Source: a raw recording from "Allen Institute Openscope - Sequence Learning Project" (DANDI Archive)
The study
Head-fixed mice on a running wheel passively watch three 2 s greyscale natural movie clips (A, B, C) while a multi-plane two-photon microscope images four visual cortical areas at two depths each. Random-order sessions come before and after training sessions, in which A-B-C repeats for 50 min, followed by 20 min of random order. The collection was made to ask whether cortical neurons come to predict a learned sequence, and whether this is common to several areas.

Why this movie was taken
It is one excerpt of many, not chosen for its content, from a training session (repeats 289-299 of 500, 29 min in; two earlier training sessions on record). Awake female mouse 687158, 131 days old, Cux2-CreERT2;Camk2a-tTA;Ai93: GCaMP6f in upper-layer excitatory neurons, brighter when a cell fires. Anteromedial visual cortex (AM), one plane 168 µm deep. Left: fluorescence. Right: same field as dF/F against each pixel's median in this clip, 0% black to +33% white; flickering speckle is noise. 142 frames, about 0.42 s apart (four raw frames averaged), 0-59.32 s; 1.21 µm pixels; motion-corrected, smoothed. Clips run back to back: A starts at 4.7 s and about every 6 s after; B and C follow at 2 s steps. Running speed is 0 throughout.

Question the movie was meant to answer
Does fluorescence of cells in this field change over the minute, where and when, and does any change relate to the repeating clips?

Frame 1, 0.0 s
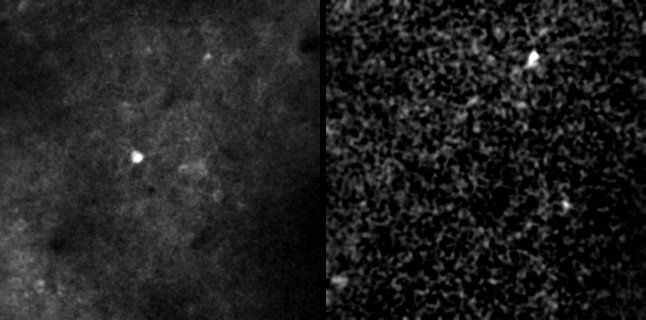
These are layer 2/3 excitatory neurons in AM, a higher visual area, sampled in one thin plane 168 µm down. When such a neuron fires, calcium enters through voltage-gated channels and binds GCaMP6f, which brightens within a fraction of a second and fades over roughly a second, so each frame reports recent spiking rather than single spikes. The haze between somata is mostly out-of-focus dendrites and axons, and the dark gaps are probably blood vessels that absorb light.

The mouse is awake and still while clips A, B and C repeat. Neurons driven by clip content should brighten at the same phase of each 6 s cycle; spontaneous or state-driven firing need not. After hundreds of repeats, responses may also have adapted or come to reflect expectation.

By the stated timing, clip A is in its last second. Activity is sparse: one neuron is strongly above its own median in dF/F and matches a small bright soma in the fluorescence, so it has probably just fired. A weaker spot, also over a faint soma, and a diffuse patch near the field's edge are less certain. The brightest soma shows no dF/F rise, so its brightness reflects a high baseline, perhaps from heavy indicator expression or altered calcium handling, rather than a change in firing now.

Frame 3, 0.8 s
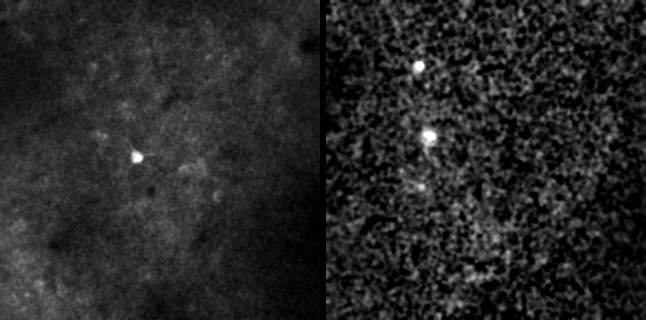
Activity has passed from one small set of neurons to another. The neuron that was active at the start fell to about half within 0.4 s and is now close to background, as expected once a brief burst ends and calcium is pumped out and released from GCaMP6f. The weaker spot and the edge patch vanished within one frame, so they remain uncertain.

Two other layer 2/3 neurons, quiet 0.4 s ago, have switched on together, each matching a soma now visible in the fluorescence. The larger has a thin dF/F tail, possibly a dendrite filling with calcium. A weaker third spot is doubtful. The neuropil also looks slightly brighter, perhaps from shared input, though a small focus shift could do the same.

Clip B began at about 0.7 s, so these cells could be responding to its onset, to the end of A, or to neither. One pass cannot separate these; firing at the same phase around 6.8 s would favour a clip-driven response.

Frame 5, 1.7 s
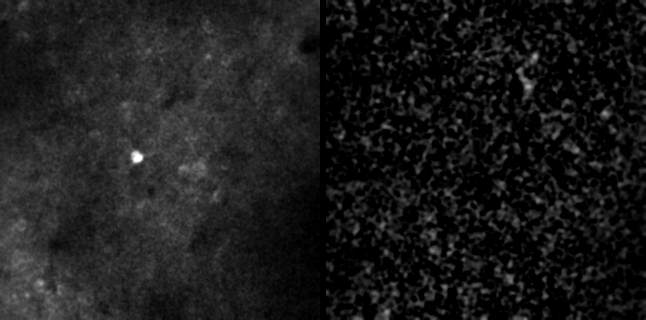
The two neurons that fired together near the start of clip B have gone quiet: both were down to faint traces by 1.3 s and to background by 1.7 s, and their somata have sunk back into the fluorescence haze. That is quick even for GCaMP6f, which suggests short bursts that stopped soon after 0.8 s.

Other, weaker sources followed. At 1.3 s a few small spots appeared; another, toward the field's edge, is now barely above noise. One persists dimly and has become a chain about 35 µm long that leads back to the neuron that was active at the start, whose soma has brightened weakly again. It is therefore probably calcium in a dendrite of that cell lying in the plane, rather than a separate soma.

The neuropil has also dimmed across nearly the whole field. Shared input to these axons and dendrites may have dropped a second into clip B, but a focus shift would also do this. The next B clip, at about 7.7 s by phase, is the fair test.

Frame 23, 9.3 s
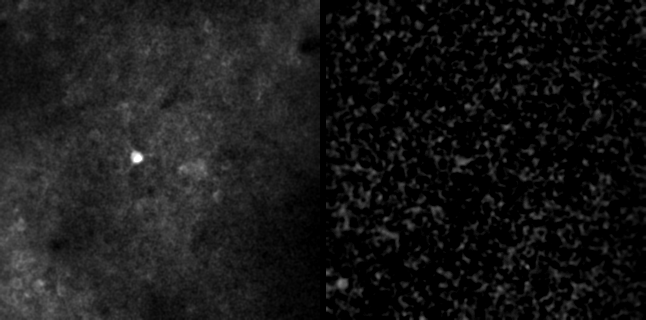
AM keeps handing activity between small, changing sets of layer 2/3 neurons, with the fullest burst just after clip A began. A soma at the field's edge fired 0.7 s into the first C. About 0.8 s into A, another soma rose strongly in dF/F and brightened in the fluorescence, with weaker spots elsewhere and a neuropil rise over one side of the field. By 1.2 s into A that soma had largely faded, and a cell beside the persistently bright soma, already rising, had become the strongest source. It was nearly at background 0.4 s later. This could be shared visual input early in A, but one pass cannot exclude a spontaneous event. The uneven rise argues against a uniform brightness change, though not against tissue tilt. By B's onset these sources had faded, leaving one small spot elsewhere and diffuse neuropil patches.

During B the neuropil stayed modest, with one source at the field's edge. Now, 0.6 s into C, a weaker spot lies about 18 µm from it, so it is probably a neighbouring cell. The elongated source seen late in the first B is absent 1.3 s into this one, but the phases differ by about 0.3 s, so this is only weak evidence against clip locking. The persistently bright soma remains steady.

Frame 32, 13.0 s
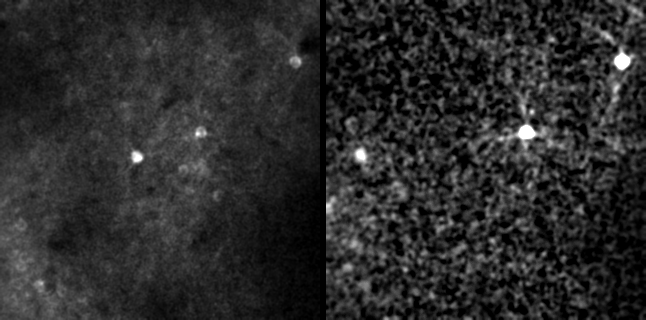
Several layer 2/3 neurons have fired almost together, about 0.3 s into clip B. Two somata that were at background 0.4 s earlier now stand out strongly in both fluorescence and dF/F, and thin processes radiate from them, most likely dendrites filled with calcium by back-propagating spikes or local input. A third cell is active far across the field, and the neuropil rose almost everywhere. Shared synaptic drive would explain this. A small focus shift could add to the haze, but the fixed somata and processes brightened with it and kept their pattern, so focus is unlikely to be the main cause.

Clip A's onset had drawn only weak spots. About 1.1–1.5 s into A, the soma beside the persistently bright cell fired strongly and was silent by 12.6 s. This is the same cell that fired 0.8–1.2 s into the previous A, so it is the first candidate for a clip-locked response. The corner source seen faintly in C also reactivated during A, so it is not confined to one clip.

The timing of the B burst resembles the pair near the first B onset, but the intervening onset brought no comparable burst, so any B response is unreliable at best.

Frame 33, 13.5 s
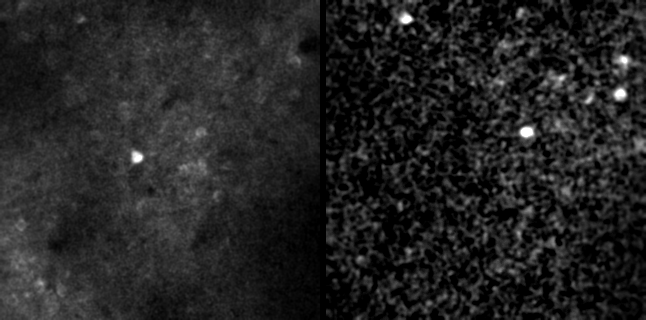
The co-active burst is already breaking up 0.8 s into clip B, and firing is passing to other layer 2/3 neurons. Of the three cells active 0.4 s ago, the far one has fallen nearly to background, the one near the vessel has lost about two thirds of its rise, and the central one about half. The central cell probably fired more spikes or for longer. The thin processes have faded before its soma, as expected if they are dendrites, since their high surface-to-volume ratio clears calcium faster.

Two more compact sources have appeared. One matches a small soma newly visible in the fluorescence, far from the first group. The other lies about 40 µm beyond the fading cell near the vessel, where a process ran before, so it is probably a neighbouring soma, though calcium in that dendrite is possible.

The neuropil has dimmed over much of the field, with weak patches left near the active cells, so any shared drive was brief. This sequential recruitment does not itself show clip locking.

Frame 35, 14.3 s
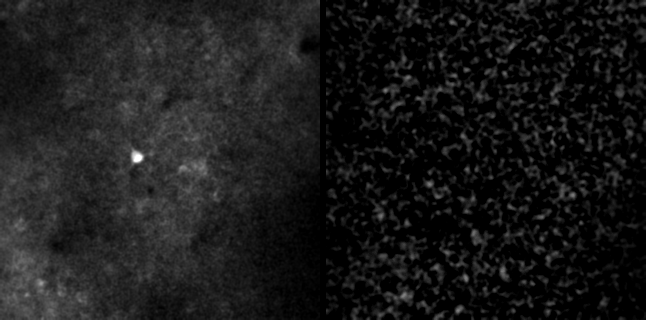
The burst has now died out across this AM field, leaving no layer 2/3 soma clearly above its median 1.6 s into clip B. The cells dropped out in turn. The central neuron, still strong at 13.5 s, was almost at background 0.4 s later, so its spiking probably stopped soon after 13.5 s. The source beside the fading cell near the vessel weakened over the same step. The small soma far from this group stayed strong in both fluorescence and dF/F until 13.9 s, then vanished by 14.3 s, so its firing probably ended later.

A few fainter spots at 13.9 s were brief and mostly remain doubtful. One of them, 1.2 s into B, sits where a spot also lit about 1.4 s into the first B, with a small matching soma both times, though not in the second B.

The neuropil has sunk almost everywhere, but only to about its level before the burst. The shared drive has therefore ended, and this is not a special low phase of B.

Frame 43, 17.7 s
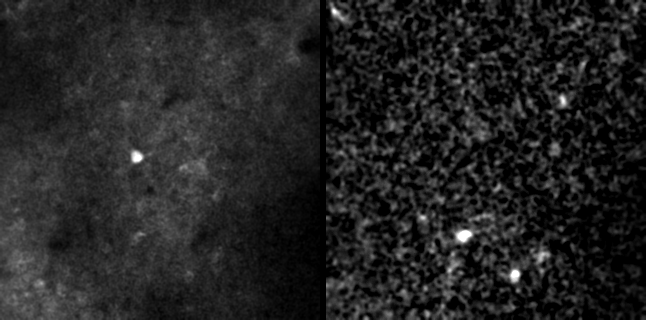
Firing in AM stays sparse and keeps changing hands. As clip C began, one layer 2/3 neuron fired strongly: its soma lit up as a ring, because GCaMP6f is largely excluded from the nucleus. It was near background by 15.6 s. Its rise coincided with C's onset, which leaves little time for a visual response, so late-B content, expectation or spontaneous firing are all possible. The same soma had brightened weakly around the previous C onset, at 8.4–8.8 s.

About 0.9 s into C, the small soma that had fired 0.8–1.2 s into B fired again, and the cell near the vessel returned weakly late in C, so both are active in more than one clip. Half a second into A, a different soma near the field's edge fired, and by 17.7 s it had fallen silent while two others became strongly active with weaker companions and diffuse neuropil. This resembles the burst early in the first A, but the cell beside the persistently bright soma, active 0.8–1.5 s into both previous A clips, is not.

The neuropil rose at 16.4 s, before A, sank at 17.2 s and rose again, so its swings do not simply follow the clip onsets.

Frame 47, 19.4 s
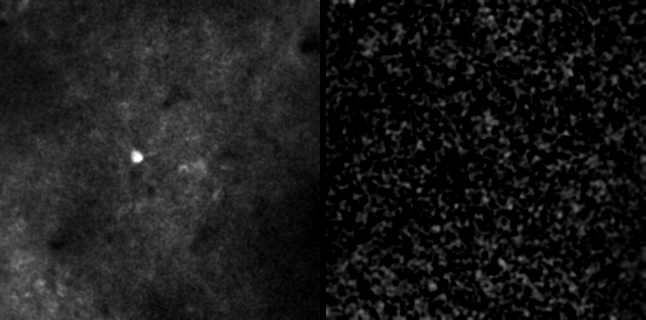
AM has gone quiet as clip A gives way to B. The two layer 2/3 neurons that were strongly active 1 s into A had both dropped to background by 18.1 s, and part of the neuropil rise went with them. The simplest reading is that two brief bursts ended at nearly the same time.

Firing then passed to others. A source at the field's edge was strong at 18.1 s and faded over the next frame. At 18.5 s, near the end of A, a soma between the persistently bright cell and the nearby group of visible somata fired strongly, with a diffuse weaker patch elsewhere and a partial return of the neuropil. That soma was gone by 18.9 s, too brief to suggest sustained drive.

No neuron stands out 0.2 or 0.7 s into B, unlike the burst around this phase one cycle earlier. That further weakens a reliable B-onset response. The neuropil was still somewhat raised at 18.9 s and has now settled to its usual level, so B brought no unusual loss.

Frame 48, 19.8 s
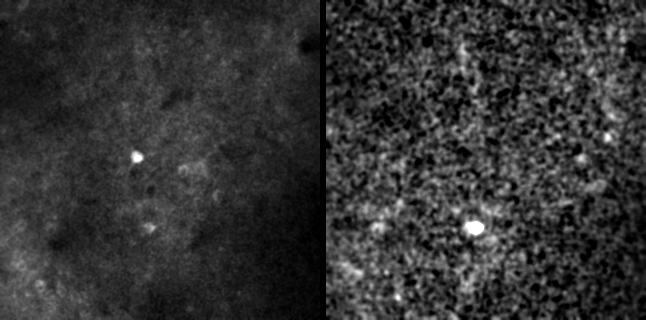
One layer 2/3 neuron has fired strongly about 1.1 s into clip B, ending the lull. Its soma was at background 0.4 s ago and now exceeds the top of the dF/F scale, with a matching bright soma newly visible in the fluorescence, so a burst of several spikes probably loaded it with calcium within one frame. Weaker spots appeared elsewhere, including one level with it across the field and a few near the opposite edge. These may be less active cells or processes, but one frame cannot confirm them.

The neuropil rose at the same time over the whole field, more than at any earlier moment, which fits a pulse of shared synaptic input to AM. The fixed somata and fine processes brightened with the haze and kept their pattern rather than blurring, so a focus shift is an unlikely main cause.

At nearly this phase of the first B, the neuropil was dimming instead, so the pulse is not a regular feature of B.

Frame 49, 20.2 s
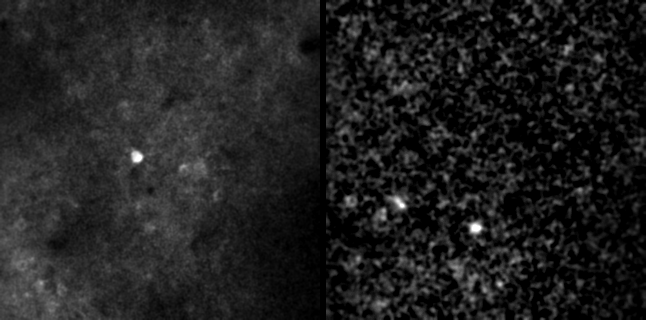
The neuron that burst 0.4 s ago has probably stopped or slowed its firing. Its soma is still the strongest dF/F source, but the signal has shrunk and the cell has nearly sunk back into the fluorescence haze, as expected while calcium is cleared and GCaMP6f releases it.

A second source is rising as this one falls. A faint spot from the previous frame has strengthened into a short streak with one brighter end. No soma stands out there in the fluorescence, so this is probably a stretch of dendrite, or a cell grazed at its edge, rather than a soma cut through its middle. Two weaker sources lie beside it. One is faintly ring-like and possibly a soma with a dark nucleus; another sits at the site that lit 1.4 s into the first B and 1.2 s into the third. Now, 1.4 s into the fourth, it has brightened again, though weakly. That makes it a tentative B-locked candidate, missing in the second B.

The spots near the opposite edge have vanished and remain doubtful. The neuropil has dropped across nearly the whole field, so its rise was a short pulse, which does not by itself show clip locking.

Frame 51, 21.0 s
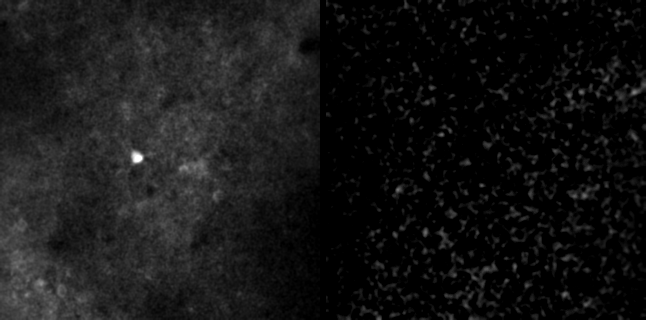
AM has swept through one more brief activation and then gone nearly silent as clip B gave way to C. The neuron that burst at 19.8 s and the streak-like source had both fallen to or near background by 20.6 s. Meanwhile one soma in the visible group beside the persistently bright cell switched on as a ring in both fluorescence and dF/F, consistent with GCaMP6f filling the cytoplasm around a dark nucleus. By 21.0 s, 0.3 s into C, that signal was gone too, so its firing was probably a short burst.

The ring-shaped soma that fired around C's onset one cycle earlier is a different cell, far from this group, and it stayed silent this time. The present cell rose just before the switch, too early for a response to C's images, leaving late-B content, expectation or chance.

The neuropil has sunk further, least toward the edge farthest from the bright cell. Less shared input could explain this. A slight tissue tilt could add to the unevenness, though the visible structure stays sharp.

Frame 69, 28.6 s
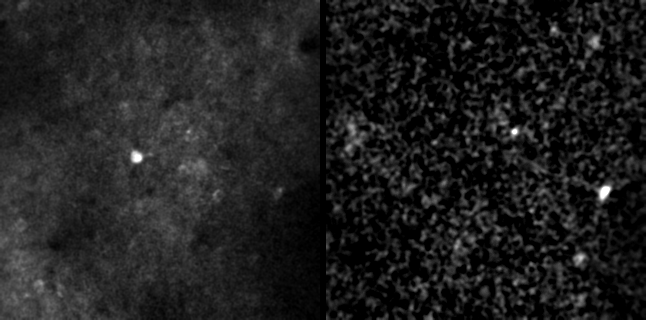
AM went from its quietest point to a strong single-cell burst, then kept passing activity among sparse layer 2/3 sources. Through the second half of C no soma stood out, and neuropil reached its lowest level so far at 22.3 s. From 0.3 s into A, a soma in the visible group near the persistently bright cell rose, and by 0.8–1.2 s calcium lit branches radiating from it. This is probably its dendritic tree, loaded by back-propagating spikes, with local synaptic input possible.

That cell was silent 1.6 s into A, when two others fired: the soma that led the first A burst, which stayed strong into B, and a ring-shaped soma with a tapering process. Late in B a streak lit where a weaker source had joined the A burst. Then a ring-shaped soma near the field's corner fired strongly as the group soma returned. The soma from the first A also brightened modestly during C, so it is not confined to A.

Every A pass viewed so far has contained strong firing 0.8–1.2 s in. One cell led this in the first two passes only, and the soma shared by the first and fourth fired at different delays, so no single neuron explains it. Now, as C ends, two somata are active and neuropil is raised. That is too early for A's images, and the low neuropil just before the previous A argues against reliable anticipation.

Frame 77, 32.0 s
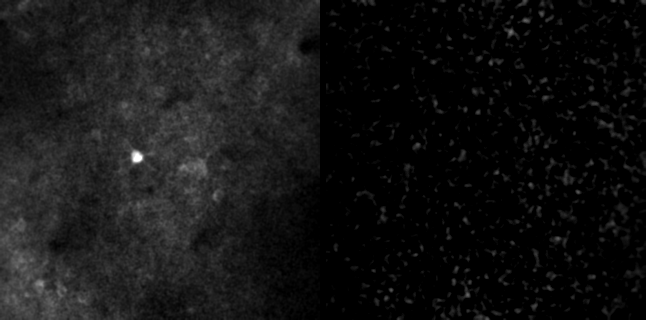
AM drops the two somata active at the end of C within 0.4 s, passes through scattered weak firing, and falls almost silent by 1.3 s into clip B. Neuropil was broadly raised 0.3 s into A, but by 1.2 s into A it had dimmed and only one modest source remained. The strong firing seen 0.8–1.2 s into each earlier A pass is absent, and no frame in that window shows it, so the pattern is not obligatory.

Several weak sources then appeared late in A. Just before B's onset, a small soma and a nearby streak, possibly dendrite, became strong while the neuropil rose again. The soma is the neuron that was active late in A when the clip began, but it had also fired weakly during C, so late-A tuning is only a possibility. Neither source was strong by 31.6 s, when a different compact source was active; it too has now faded.

The neuropil loss is greatest on the side that brightened most in early A, like the uneven fall at 21.0 s. Shared input could fluctuate regionally; a slight tissue tilt remains possible, although the visible somata stay crisp. Low neuropil late in B also occurred in C, so it does not mark one clip.

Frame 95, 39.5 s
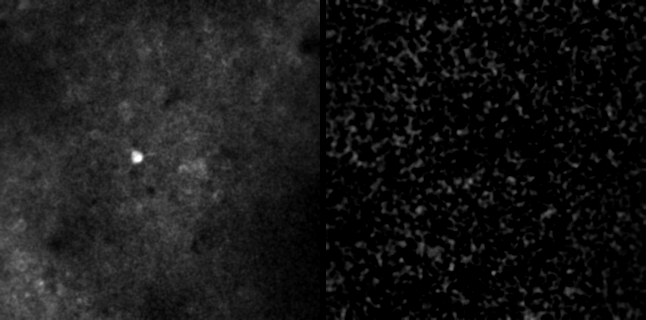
AM recovers from the lull at 32.0 s through repeated use of a few layer 2/3 neurons, then goes quiet again. By half a second into clip C, two somata on either side of the persistently bright cell fire strongly. A third, weaker source is the soma that led the first A burst and fired late in the fourth A. One of the three was already strong at C's onset, too early for C's images. All fall nearly silent late in C.

As A begins, one of the strong pair fires again. The soma shared with the first and fourth A passes then fires strongly from 0.5 to 1.8 s into A and is still modestly active 0.3 s into B, the longest spell of activity in any cell so far. At 36.6 s, still 0.2 s before B, it is strong together with the other soma of the pair and a soma beside the visible group. A visible-group soma with a calcium-filled process, probably dendrite, joins them just after B begins.

The cluster of firing therefore started before B, so it cannot be a response to B's onset, and its cells are not those of the burst at 13.0 s. Several also fire in more than one clip, which suggests broad tuning or spontaneous excitability.

No soma is active 1.6 s into B or 0.8 s into C. Neuropil stays above its 32.0 s level, so quiet somata need not accompany deep neuropil loss.

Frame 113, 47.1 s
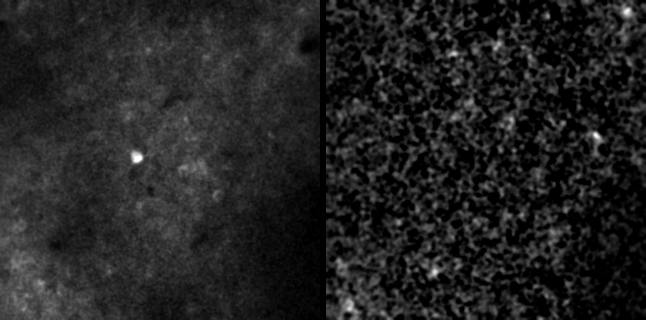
AM keeps its sparse relay going, with a different layer 2/3 neuron dominating each moment. A soma near the field's edge fires late in C. A diffuse patch at A's onset, with no soma visible there, gives way to a compact source 0.9 s into A and another at 1.3 s. At 0.6 s into B, a ring-shaped soma far from the bright cell fires strongly in both fluorescence and dF/F. It is the cell that fired around C's onset near 15 s, so it is not tied to one phase of the sequence. Just before C, a small compact soma takes over. The weaker spot near the former ring is displaced from it by about 20 µm and is probably a neighbour. Each of these sources is strong for only one frame, consistent with short bursts.

The single strong soma in B does not repeat the multi-cell firing around the last B onset.

Neuropil is raised late in B, falls steeply in C, then recovers 0.4 s into A with scattered modest sources. Shared visual input at A's onset could explain that rise, but the equally broad late-B rise favours a spontaneous or state-driven fluctuation.

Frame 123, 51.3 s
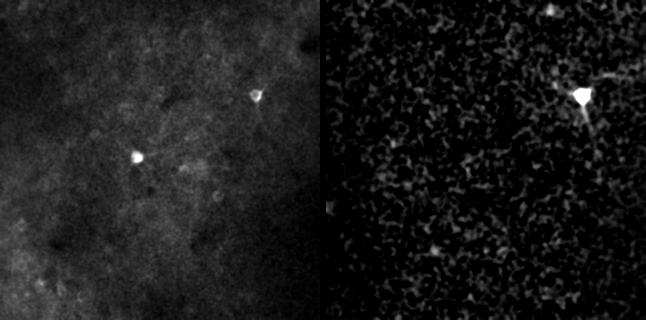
Firing in this AM field still passes between sparse layer 2/3 neurons, ending in a strong single-cell burst 0.6 s into clip C. That soma now shows as a ring with calcium-filled processes tapering away from it, probably dendrites lying in the plane. Calcium reaching them suggests several spikes back-propagating, though local input could add. It is the same soma that fired late in A at 24.4 s, so it is not confined to C. Neuropil is near its usual level now, as it was at the peak of another ring-shaped soma, which rose from 0.7 s into A and was gone by 1.7 s. Strong bursts therefore need no field-wide rise.

No soma stood out 0.5 s into B, further weakening the B-onset link. From 0.9 s into B several cells fired in turn, first two near the field's edges. At 1.4 s into B the visible-group soma nearest the persistently bright cell fired, with short streaks, possibly dendrites, beside it, then weakened over the next frame. It is the same ring-shaped cell that fired late in B at 20.6 s. Both of its clear bursts in this clip have come 1.3–1.8 s into B, but they are only two of nine B passes, so late-B tuning is possible rather than shown.

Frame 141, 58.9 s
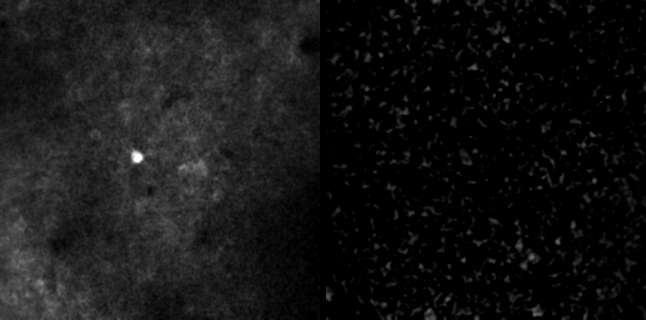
AM fires one more multi-cell burst, thins out, and then falls silent late in C. The ring-shaped soma stayed strong at 51.7 s beside the neuron that had burst at 19.8 s, and had stopped by 52.6 s, its dendrites fading with it. A source in a far corner was active as C ended and into the start of A. About 1.1 s into A, three sources were active together: a strong soma beyond the visible group, a compact source with a faint process, and a weaker one that is the cell beside the persistently bright soma. None remained 0.4 s into B, so that onset again drew no burst.

This restores some support for firing about 1 s into A. The cell beside the bright soma has now fired 0.8–1.5 s into three of the nine completed A passes and never as strongly elsewhere, which makes it the best single-cell candidate, though an unreliable one.

B passed with only faint spots. One soma fired strongly at C's onset as the neuropil recovered, and two modest sources followed. The neuropil then dropped broadly within one frame at 57.6 s and is still low 0.2 s into A. So abrupt a step rules out bleaching as its main cause and suggests a sudden loss of shared drive, or possibly a focus change. Brief sparse bursts are clear, but no neuron has shown reliable clip locking.

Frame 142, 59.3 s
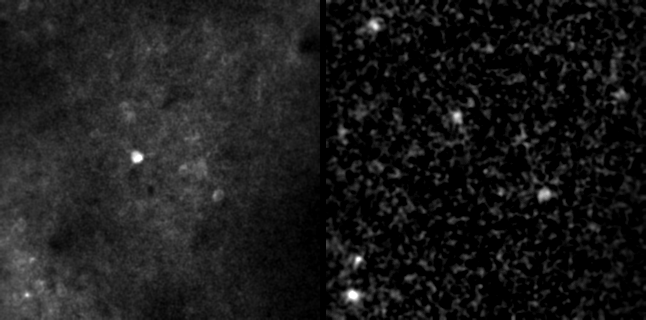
AM breaks its silence in a single 0.4 s step: about five separate sources light up together 0.6 s into clip A. One is a ring-shaped soma just beyond the visible group, brighter in both fluorescence and dF/F, so this layer 2/3 neuron has probably just fired. Another lies above the persistently bright cell, where a weaker source also lit 0.2–0.6 s into the A at 29 s. Two near the field's edge are very compact, and one of them tapers into a short tail, so they may be dendrites or the caps of cells grazed by the plane. The fifth, in a far corner, has only a faint fluorescence match.

The neuropil also recovers broadly to about its usual level. Shared visual input early in A would explain this, as would a spontaneous event; a focus shift could add haze but hardly such scattered peaks.

This modestly supports a loose tendency to fire early in A, but the clip ends here, so it cannot be tested further, and locking of individual neurons remains unproven.

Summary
Layer 2/3 excitatory neurons in AM fired sparsely and briefly, with activity passing among small sets of cells, several of which were used again later. Spiking admits calcium, which brightens GCaMP6f; the signal then falls as calcium is cleared, usually within one to three frames here. One cell was active at 0.0 s, and two others had replaced it by 0.8 s. At 13.0 s, early in B, several neurons and the neuropil rose together and calcium filled thin processes, probably dendrites. By 13.5 s firing was shifting to other cells, and by 14.3 s it had died out. One soma burst at 19.8 s amid the largest neuropil rise of the clip, while another fired at 51.3 s with neuropil near its usual level, so single-cell bursts did not require a field-wide rise. One soma was strong for most of 35.3–36.6 s, and by 36.6 s, just before B, three were strong together. Neuropil was deeply low around 22.3, 32.0 and 57.6–58.9 s, the last ending abruptly with about five sources at 59.3 s. Lateral position held within about 0.3 µm, and fine structure kept its pattern and brightened with the haze, so neuropil swings are probably mostly neural. Small focus shifts are not excluded. The persistently bright soma showed no clear transient.

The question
Partly. Fluorescence clearly changes: scattered somata brighten at 0.0, 13.5, 19.8 and 59.3 s and are silent at 39.5 s. A reliable relation to the clips is not established. Strong firing 0.5–1.4 s into A occurred in nearly every pass except that at 28.8 s, but windows of similar length in B were almost as active, and shuffling cycle phases gave no significant population locking. C was somewhat quieter, also within chance.

Single cells give candidates. The cell beside the bright soma fired 0.8–1.5 s into three A passes (near 5.7, 12 and 54 s). In a random-order session of the same mouse a day later, the matching cell fired 0.9–1.3 s into two of five A presentations, but also in other clips and grey. A small site lit 1.2–1.4 s into three of the first four B passes and in none later; it did not repeat in that session. Neither is reliable. That need not mean unresponsive: in V1, responses to repeated natural movies are sparse, well timed and stochastic across trials (PMC8397750). The apparent B-onset bursts do not hold together: the one near 37 s began before B and used different cells from 13.0 s. Ten cycles in a fixed order cannot separate image responses, expectation and spontaneous firing; traces per cell over all 500 repeats, compared with random-order sessions, are needed.

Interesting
First, the persistently bright soma looks filled rather than ring-shaped and stays steady here. It is not an unresponsive cell: in a session three days earlier the matching neuron fired repeatedly while the mouse sat still, and its whole dendritic tree filled with calcium. Excess indicator or indicator in its nucleus could explain the high baseline; its silence now may simply be lack of drive. The fluorescence display is clipped at this soma, but dF/F is also flat. A z-stack, nuclear-to-cytoplasmic ratios across sessions and histology would test this.

Second, the neuropil rose and fell within seconds although the mouse never ran, most sharply at 19.8–20.2 s. Arousal without locomotion could modulate AM. Brief field-wide events resembling interictal spikes are another possibility to exclude, since they were reported in one of seven Cux2-CreERT2;Camk2a-tTA;Ai93 mice (PMC5604087), though most swings here are graded and small. My confidence in any one cause is low. Pupil size, z-position estimated from a reference stack, full-rate traces and the simultaneously imaged areas would help.

Third, calcium spread into apparent dendrites during strong bursts (13.0, 23.6–24.0 and 51.3 s), and at 13.5 s it faded from the processes before the central soma. This suggests back-propagating spikes with faster dendritic clearance. I am moderately sure of the spread, less of its cause. Faster imaging of sparsely labelled cells, with spikes recorded electrically, could separate back-propagation from local input.

